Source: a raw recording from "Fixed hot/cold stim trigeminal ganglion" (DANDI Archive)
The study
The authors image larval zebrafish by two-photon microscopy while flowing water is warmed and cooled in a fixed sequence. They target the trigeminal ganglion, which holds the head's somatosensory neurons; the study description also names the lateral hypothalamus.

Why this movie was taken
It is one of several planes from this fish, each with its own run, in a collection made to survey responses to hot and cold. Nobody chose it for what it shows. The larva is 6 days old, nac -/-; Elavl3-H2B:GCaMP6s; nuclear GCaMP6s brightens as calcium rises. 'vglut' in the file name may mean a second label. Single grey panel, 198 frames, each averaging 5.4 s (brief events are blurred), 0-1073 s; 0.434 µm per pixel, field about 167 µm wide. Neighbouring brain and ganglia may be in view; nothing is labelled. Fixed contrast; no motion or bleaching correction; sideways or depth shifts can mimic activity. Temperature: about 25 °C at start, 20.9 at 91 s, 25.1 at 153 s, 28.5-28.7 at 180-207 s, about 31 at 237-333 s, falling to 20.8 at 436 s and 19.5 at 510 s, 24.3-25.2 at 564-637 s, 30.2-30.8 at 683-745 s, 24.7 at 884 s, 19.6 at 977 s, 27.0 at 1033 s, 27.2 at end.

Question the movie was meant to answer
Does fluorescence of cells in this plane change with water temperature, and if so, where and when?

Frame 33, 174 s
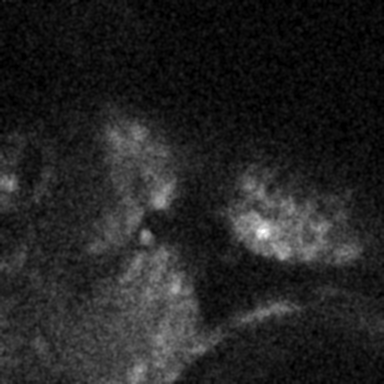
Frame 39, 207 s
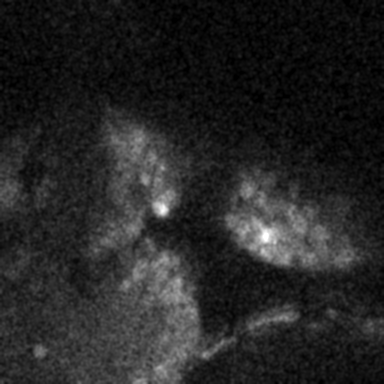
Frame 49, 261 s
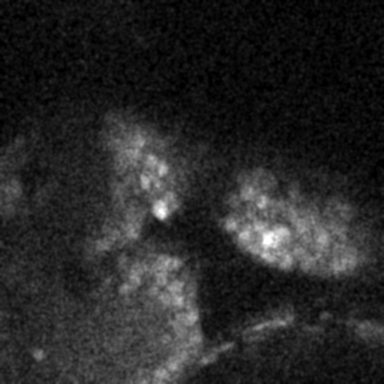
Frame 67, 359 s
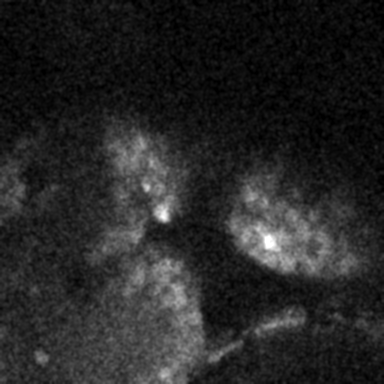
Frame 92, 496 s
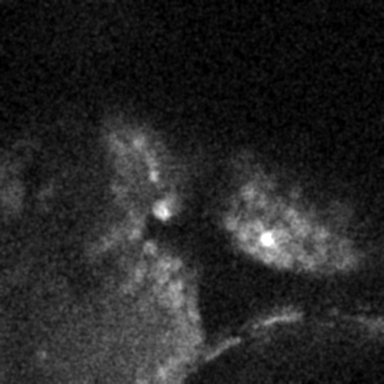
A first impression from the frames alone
A single neuron is bright in cold water and switches off near 24 °C on rewarming. Seen: bright at 398-425 s, again at 948-953 s and 1002-1008 s, and gone by 1040 s. The notes put the last loss at 1007-1013 s in a largely unchanged plane, and report a matching nucleus one plane away that brightened in all three coolings. Established: zebrafish lack TRPM8. Inference: a direct cold sensor using another mechanism, or a relay released from warm-driven inhibition. Its isolated position at the edge of the brain could suit either, and its identity is unknown.

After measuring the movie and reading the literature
One lone neuron glows when water cools
In one larval zebrafish, a single isolated cell beside the hindbrain brightened in all three coolings of the water in the recording that was best focused on it and faded as the water warmed again, but it fades gradually rather than switching off, and focus shifts distort the first recording in which it was noticed.

What could not be tested comes first: there is no true z recording, synaptic block or cell fill, so whether this is a sensor or a relay, and what cell it is, are open. The independent sample is one nucleus, one fish, three coolings in fixed order.

The nucleus sits alone in the dark gap between a strip of neurons and the hindbrain rim. In the main movie it is brilliant in the long cooling and the last cold spell and dark in hot holds. That record is impure. The first cooling gives no rise until the tissue moves (0.213 against baseline 0.216). The tissue shifts up to 9 pixels on rewarming, structural depth predicts brightness better than temperature (R2 0.48 against 0.13), and the nucleus brightens in some warm frames (14 of 102 above 0.25). So the main movie alone shows 2 of 3 coolings and does not support an off switch.

Plane 5 of the same fish, which was not used to choose the cell, centres a nucleus within 3 pixels. It brightened in 3 of 3 coolings. When cold frames were compared with warm frames of similar tissue structure, 7/7, 24/24 and 17/17 were brighter, and the same held for the unsaturated halo around the nucleus. It ranked first of 94 bright spots, most of which showed no difference. Here too 22 of 102 warm frames exceed 0.25, so it is not silent when warm. Averaging and clipping cannot produce this; imperfect depth matching remains a small risk.

The cold response is sustained, outlasting the temperature change, and graded. On cooling it builds from about 25 °C to a plateau below 22 °C. On rewarming, among comparably shifted frames, it slides from 0.302 at 22-23 °C through 0.213 at 23-24 °C to 0.068 at 24-25 °C. The reader's figure is thus roughly right for where the signal ends in plane 5, but it is a slope, and shifted main-plane frames rise again at 27-29 °C (0.315), from depth or extra warm activity.

Cold-brightened cells also occur at the ganglion edge in plane 1 and in two other fish, as expected in a collection made to find them. One in fish 83 sits alone on the brain rim; homology is a guess. The nearest paper opened, PMC9408333, states that zebrafish lost TRPM8 and that GluK2 senses cold at or below 18 °C, colder than this cell's onset. No source paper was found. What remains new is one cell's trace and position: a probable (about 85%) cold response of an expected kind.

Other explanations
1) Depth shift alone: about 8% as the whole account, but it very likely shapes much of the main-plane trace. For: R2 0.48 in main, warm brightenings during shifts, weak first cooling. Against: 48/48 matched frames in plane 5 and first rank among loci. The match is by image similarity, not measured z, so a small axial error remains.
2) Direct thermal effect on GCaMP: about 2%. Most loci show no matched difference.
3) Relay, excited by cold afferents or released from warm inhibition, rather than a direct sensor: about 40% as mechanism, compatible with the best explanation, untested.
4) Movement or arousal: about 5%. Tail movement not available; would not readily give a sustained cold plateau.
5) Extra weak or intermittent warm activity in the same cell: about 35%. Warm frames above 0.25 occur in both planes (14/102 and 22/102); frame 35 (28.5 °C, 0.223 raw-scaled) exceeds similar-looking frame 193 (26.7 °C, 0.017), similarity 0.87, too loose to exclude depth.

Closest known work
NEAREST OPENED: PMC9408333 (passages). It says TRPM8 was lost in zebrafish and zebrafish GluK2 is a cold sensor active at or below 18 °C; gluk2 loss partly alters larval cold behaviour. Same: cold sensing without TRPM8. Differs: no neuron imaging, and a colder threshold than this cell's onset (22-25 °C), so GluK2 alone does not readily explain it.
PMC8456632 (opened by passages): larvae prefer 23-29 °C and avoid cold, attributed to direct gradient sensing. Behaviour only; cites a Haesemeyer 2018 brain-wide circuit study that I could not open.
PMC5025543 (opened by passages): cold changes larval dark avoidance. Behaviour only.
PMC13398745 (opened by passages): amphibian TRPM8; did not confirm the zebrafish loss.
PMC11273221 (abstract only): cold-transducing channels beyond TRPM8. PMC9130462 and PMC5417611 (abstracts only): mammalian TRPM8 cool-sensitive trigeminal neurons.
LEFT AS NEW: only the calcium trace and lone position of this one cell. I found no zebrafish cold-cell imaging paper, but the open-access search is not proof that none exists.

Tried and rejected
Matching by sideways shift alone: in main, 0.413 cold vs 0.077 warm at dy 0-1.5, but only 0.356 vs 0.246 at dy 4.5-6; replaced by structure matching. Main-plane fading in the cold hold as adaptation: rejected, plane 5 stays high. Sharp switch at 24 °C: rejected for a slope. Adding rate of change: R2 0.69 to 0.79 in plane 5, no gain over depth plus temperature, so rate and depth are not separable. Homology with fish 83's rim cell: not established.
DATA HANDLING: each frame averages 13 raw frames (5.4 s), 1.2 px smoothed, fixed contrast. Averaging can blend tissue motion within a frame and flatten brief events, and clipping can make a plateau look flat; it cannot create a cold plateau lasting a minute or more in one nucleus of 94 loci. Motion and depth change, which were not corrected, could create part of the main-plane trace.

